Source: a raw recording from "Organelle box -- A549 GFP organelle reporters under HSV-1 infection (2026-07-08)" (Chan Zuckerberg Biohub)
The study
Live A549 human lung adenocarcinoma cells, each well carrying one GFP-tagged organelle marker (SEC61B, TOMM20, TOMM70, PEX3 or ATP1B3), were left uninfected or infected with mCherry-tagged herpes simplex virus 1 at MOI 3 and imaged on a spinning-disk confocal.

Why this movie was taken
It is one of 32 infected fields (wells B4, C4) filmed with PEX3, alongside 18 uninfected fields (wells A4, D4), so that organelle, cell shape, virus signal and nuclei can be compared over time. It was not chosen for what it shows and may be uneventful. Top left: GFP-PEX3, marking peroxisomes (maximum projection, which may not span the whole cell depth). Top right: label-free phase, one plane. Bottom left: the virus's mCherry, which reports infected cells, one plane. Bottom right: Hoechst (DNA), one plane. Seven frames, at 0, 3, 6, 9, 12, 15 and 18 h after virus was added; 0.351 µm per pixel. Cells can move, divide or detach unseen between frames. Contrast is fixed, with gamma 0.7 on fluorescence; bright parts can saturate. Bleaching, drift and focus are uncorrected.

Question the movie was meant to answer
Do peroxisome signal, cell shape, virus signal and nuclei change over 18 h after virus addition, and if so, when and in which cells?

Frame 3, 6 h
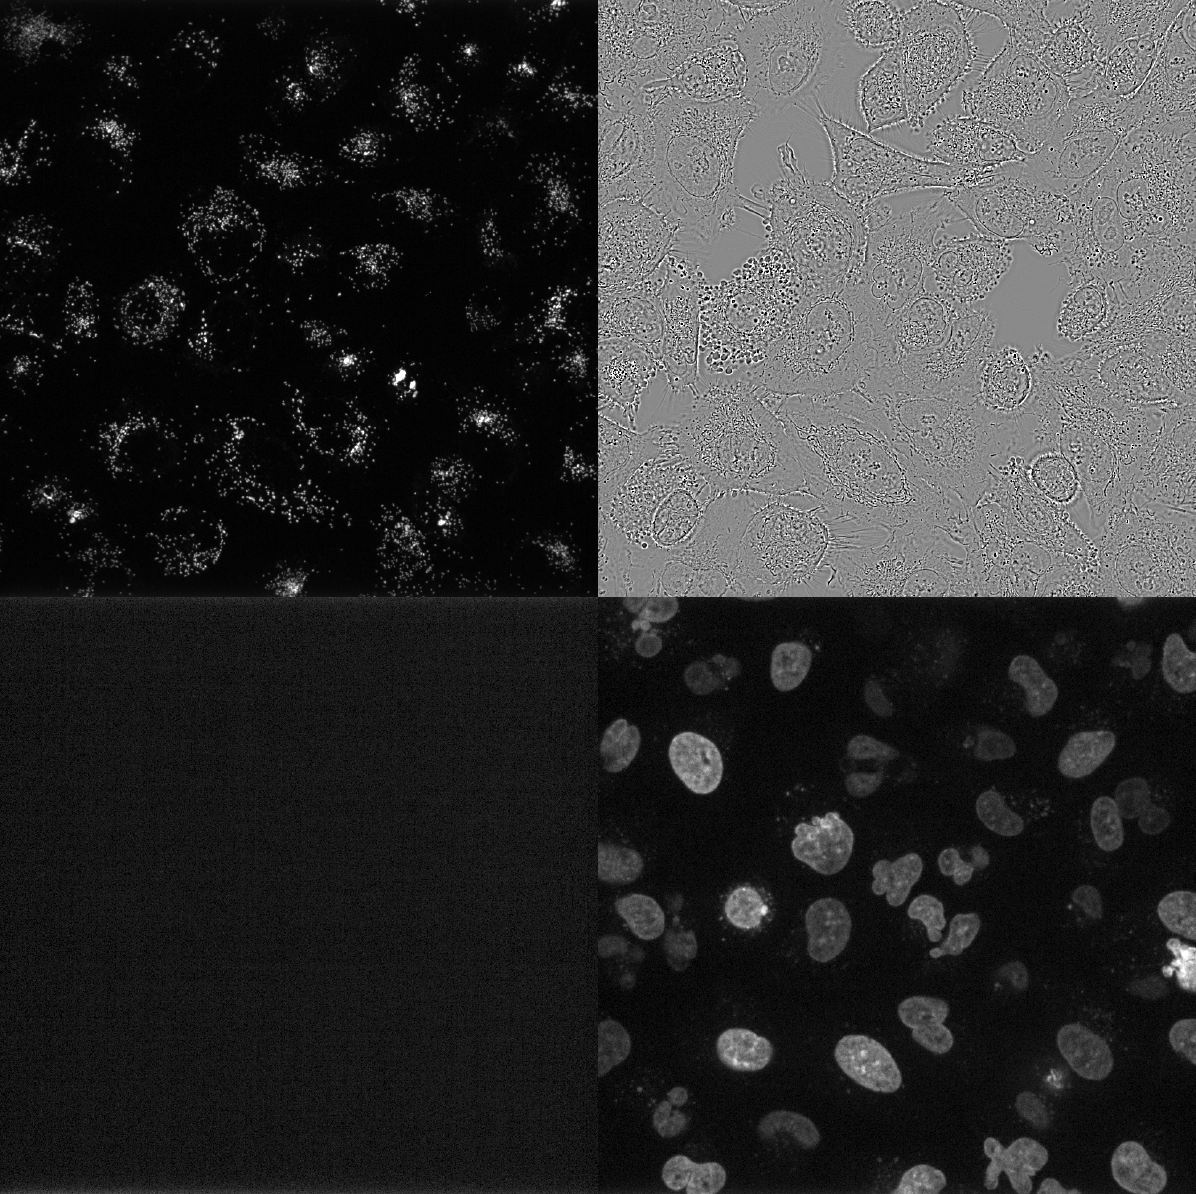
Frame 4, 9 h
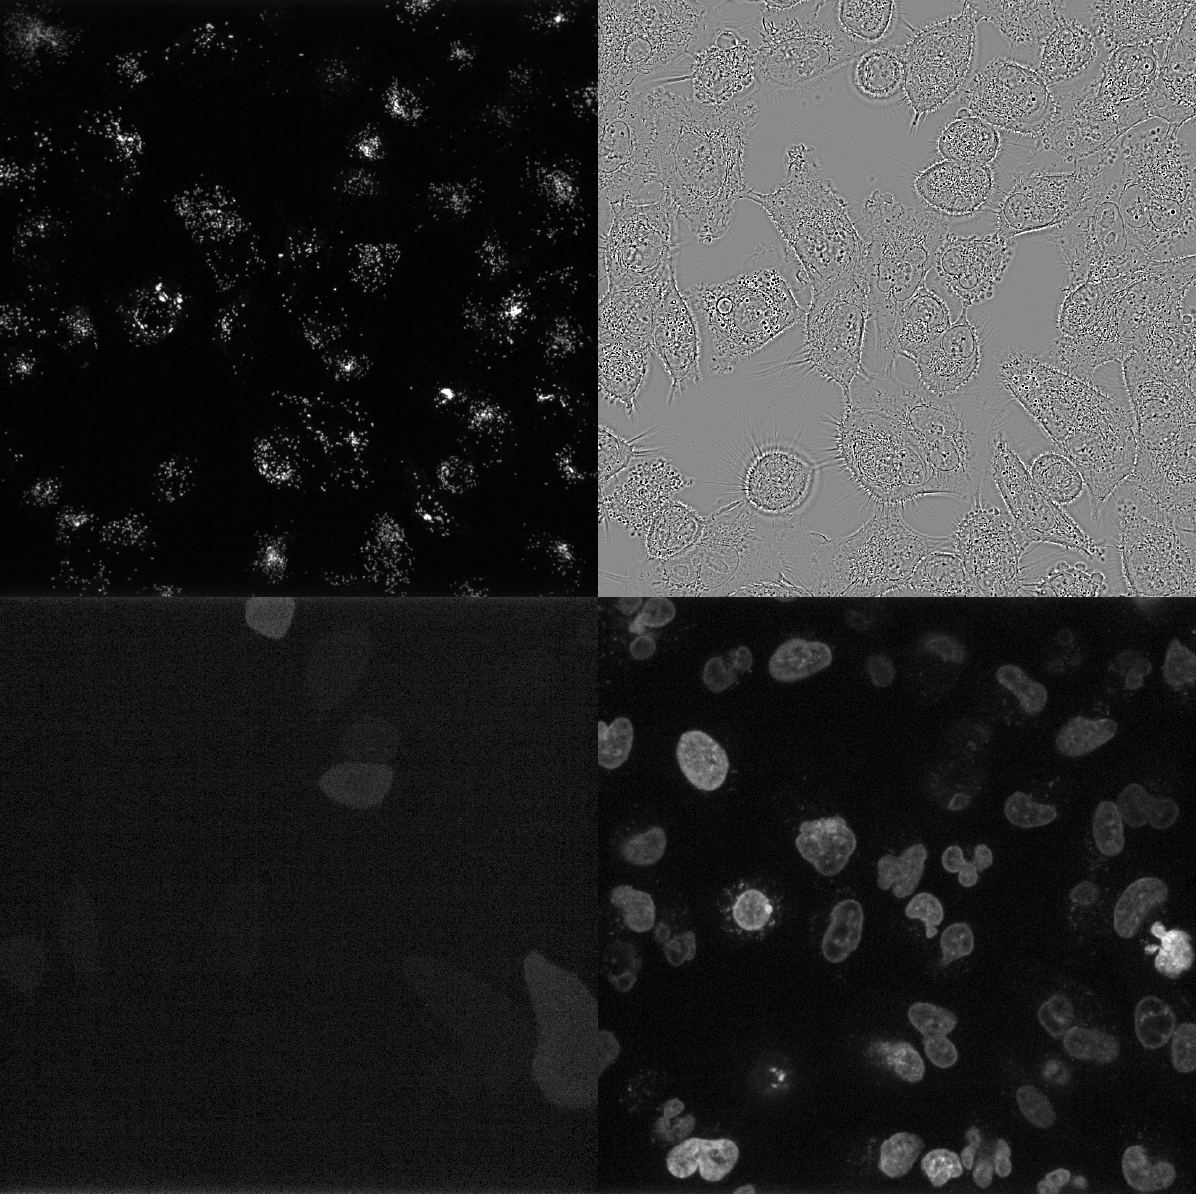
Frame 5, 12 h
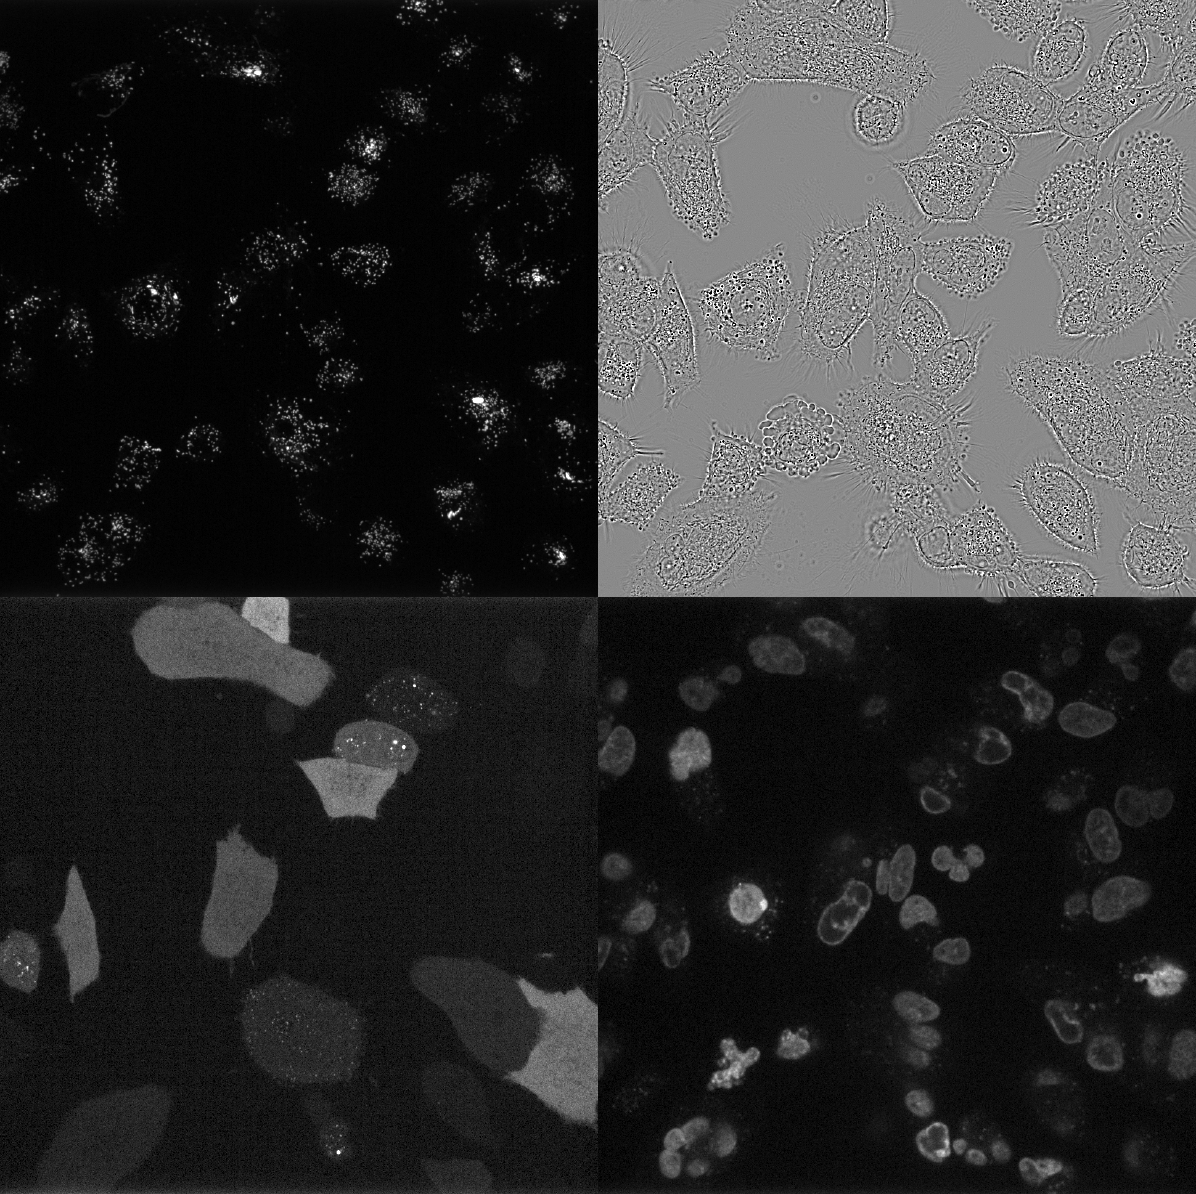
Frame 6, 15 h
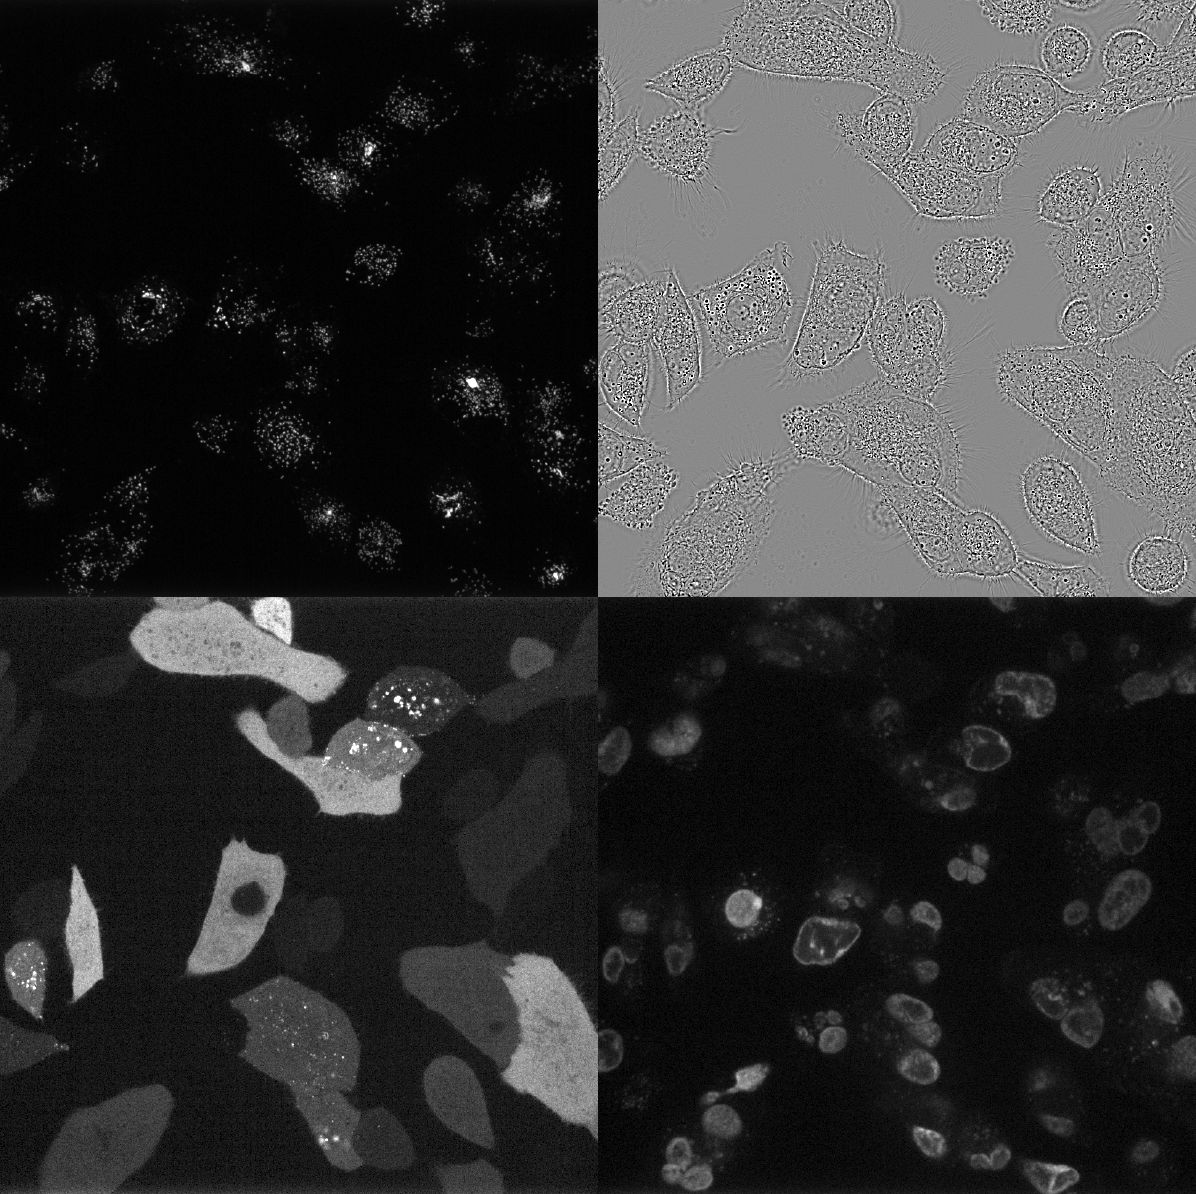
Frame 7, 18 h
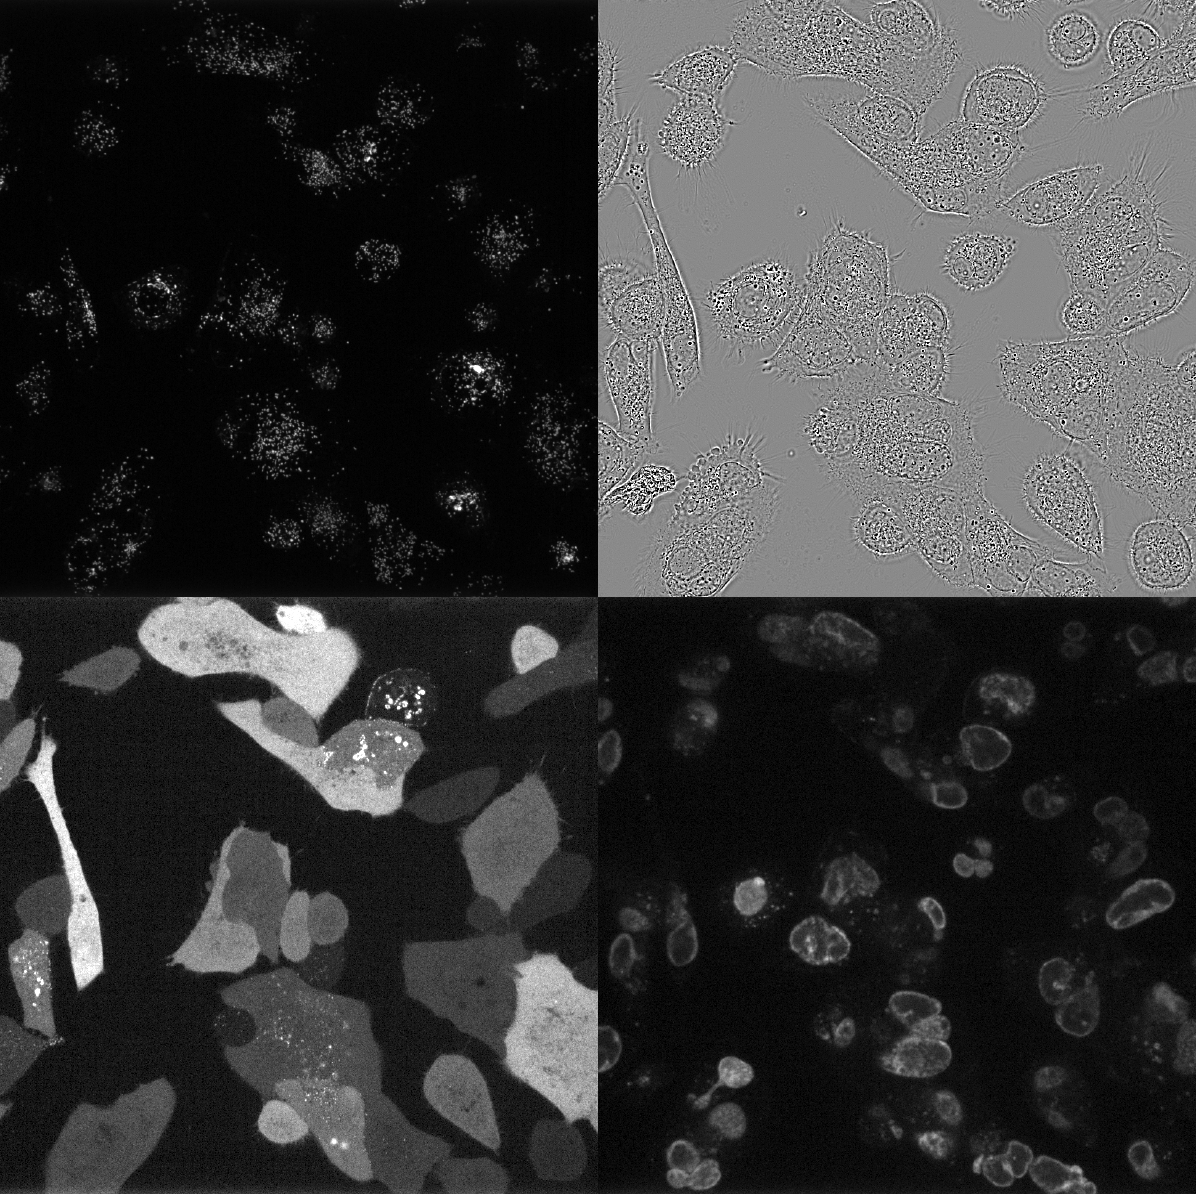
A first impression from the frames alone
The mCherry reporter takes two states: diffuse, or gathered into growing bodies with low diffuse signal. Seen: from 12 h several cells hold bright mCherry puncta over a dim diffuse background. In the upper pair these grow into large bodies by 15-18 h, while brighter neighbours stay almost uniform. Bodies therefore do not simply follow reporter amount, since the brightest cells largely lack them. Known: mCherry resists acid and proteolysis, so it can build up in endolysosomes, and HSV-1 also forms large protein assemblies. Inference: puncta-rich cells may be degrading or sequestering the reporter, or be in a different infection state, which would make diffuse brightness a poor measure of infection in them.

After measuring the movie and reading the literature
Some infected cells gather virus reporter into bodies
In 22 of 138 measured cell regions from herpes-infected wells, part of the virus's red reporter had collected into bright spots by 18 h, but these cells were not dimmer overall than the rest, and what the spots are is untested.

The cause cannot be tested here: there is no organelle, chaperone or capsid marker, no mCherry z-stack and no virus construct. What can be tested is whether the bodies exist, how common they are and whether they go with low diffuse reporter.

They exist. In the upper pair and the left-edge cell they are absent at 9 h, present at 12 h and hold more signal by 18 h. Spots above 6 noise units occur in 22 of 138 regions over four infected fields from two wells (15 of 138 with four or more spots), against three regions for the dark-spot control. Two uninfected fields show only noise.

The first reader's "two states" fails. Punctate regions were no dimmer (0.193 against 0.205, p = 0.47), and spot content is graded. Diffuse signal rose beside the bodies in three of four tracked cells; only the top cell fits, with 38% of signal in bodies and a late fall while rounding. That the brightest cells lack bodies is only partly secure: 2 of 34 in the top quartile, not tested for significance. Inserted large bodies were recovered in 29 of those 34, but in 14 of 20 above the brightest punctate region; small puncta could be hidden.

Location does not settle the cause. In one B4_1 window 16 of 20 large bodies overlay the nucleus (39% of area), but over all windows the count is 125 of 303 with about 104 expected, from repeated and imperfect detections. Phase coincidence was significant in 4 of 14 nuclear and 5 of 15 cytoplasmic comparisons, uncorrected. PEX3 coincidence appeared in 1 of 15.

Could the imaging make them? mCherry is one plane, neither projected nor averaged, so projection cannot create bodies, but bodies out of plane are missed and position over a nucleus is not proof of being inside. GFP is a maximum projection, which tends to overstate coincidence. Gamma and fixed contrast do not create them; saturation caps their mass and excluded the brightest regions.

Aggregation plus endolysosomal build-up is my first choice at about 35%, ahead of a minority fusion-expressing virus (25%) and lysosomal build-up alone (20%). The nearest paper opened is PMC3432071, on nuclear aggregates of tagged VP26; VICE domains and lysosome-resistant mCherry supply the other ingredients. What remains new is the count and timing in this reporter, useful as a caution that diffuse brightness alone misses the bodies. Construct sequence, z-stacks and VP5, Hsc70 and LAMP1 staining would decide.

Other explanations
1. A minority of genomes expressing mCherry fused to a structural protein, or a mixed stock (about 25%). For: nuclear-overlying bodies, cytoplasmic dots and edge dots occur together; one cell is mostly puncta. Against: the record says mCherry fills cells; spot content is continuous. Test needed: stock and construct sequence; cannot be run.
2. Lysosomal or autophagic build-up alone (about 20%; the first reader's lead). For: cytoplasmic clusters; mCherry survives lysosomes; nuclear location is weak overall. Against: 16 of 20 large bodies over the nucleus in one window; no depletion in most cells, although depletion is not required if synthesis continues. Test needed: LAMP1, LC3, bafilomycin; cannot be run.
3. Infection stage (about 10%). Against: bodies came within 3 h of first mCherry in the upper pair, while bright neighbours had few at 18 h; chromatin margination is seen in both kinds of cell, by eye only.
4. Debris, uptake, overlapping cells or focus (about 10%). Against: absent in controls. Not excluded for individual bodies. PEX3 peroxisomes: higher GFP at spots in 1 of 15 cell-frames (left cell, 15 h, p = 0.02), so bleed-through is unlikely.

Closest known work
Nearest opened: PMC3432071 (passages): HSV-1 with fluorescently tagged VP26 forms nuclear aggregates, with propensity depending on tag, cell type and progression of infection. Same: fluorescent bodies in a varying share of infected cells. Differs: known capsid fusion; here mCherry is mostly cell-filling, its partner unknown and nuclear location weak. Left as new: only the count and time course of bodies in this cell-filling reporter in A549 cells.
PMC5977239 (opened, passages): HSV-2 VP26-mNeonGreen gives nuclear, cytoplasmic and membrane-associated fluorescence; says earlier VP26 fusions aggregated and some reverted to non-fluorescent. Differs: virus, tag.
PMC2752995 (opened, passages): VICE domains in HSV-1 nuclei hold a misfolded GFP. Differs: transfected misfolded reporter, fixed at 6 h.
PMC3931630 (opened, passages) and PMC10085801 (opened, passages): mCherry persists in lysosomes and can be cleaved from partners. Differs: no virus.
PMC12204162 (not opened; abstract opening): HSV-1 nuclear aggregates sequestering ribosome-biogenesis factors.
PMC10374626 (not opened; abstract opening): single-cell HSV-1 heterogeneity.

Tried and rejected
Absolute spot threshold: counts scaled with noise in bright cells; replaced by a noise-relative one with a dark-spot control. Checks returned nothing and are not used. A check used an absolute threshold in hand-chosen windows, so its smaller detections include noise and edges. The top cell's region was a hand-placed ellipse, and some regions merge or split cells. Depletion of diffuse signal as bodies grow: rejected except in the top cell at 15-18 h. Peroxisome coincidence: rejected (1 of 15). Hoechst at large nuclear bodies was never higher than at random nuclear points, and lower in 4 of 14 cell-frames (upper-tail p of at least 0.95), compatible with chromatin-poor nuclear areas or with bodies above or below the nucleus. Spots outside cells: 0-17 per frame in infected and 0-1 in control fields, too close to cell edges to claim released particles.

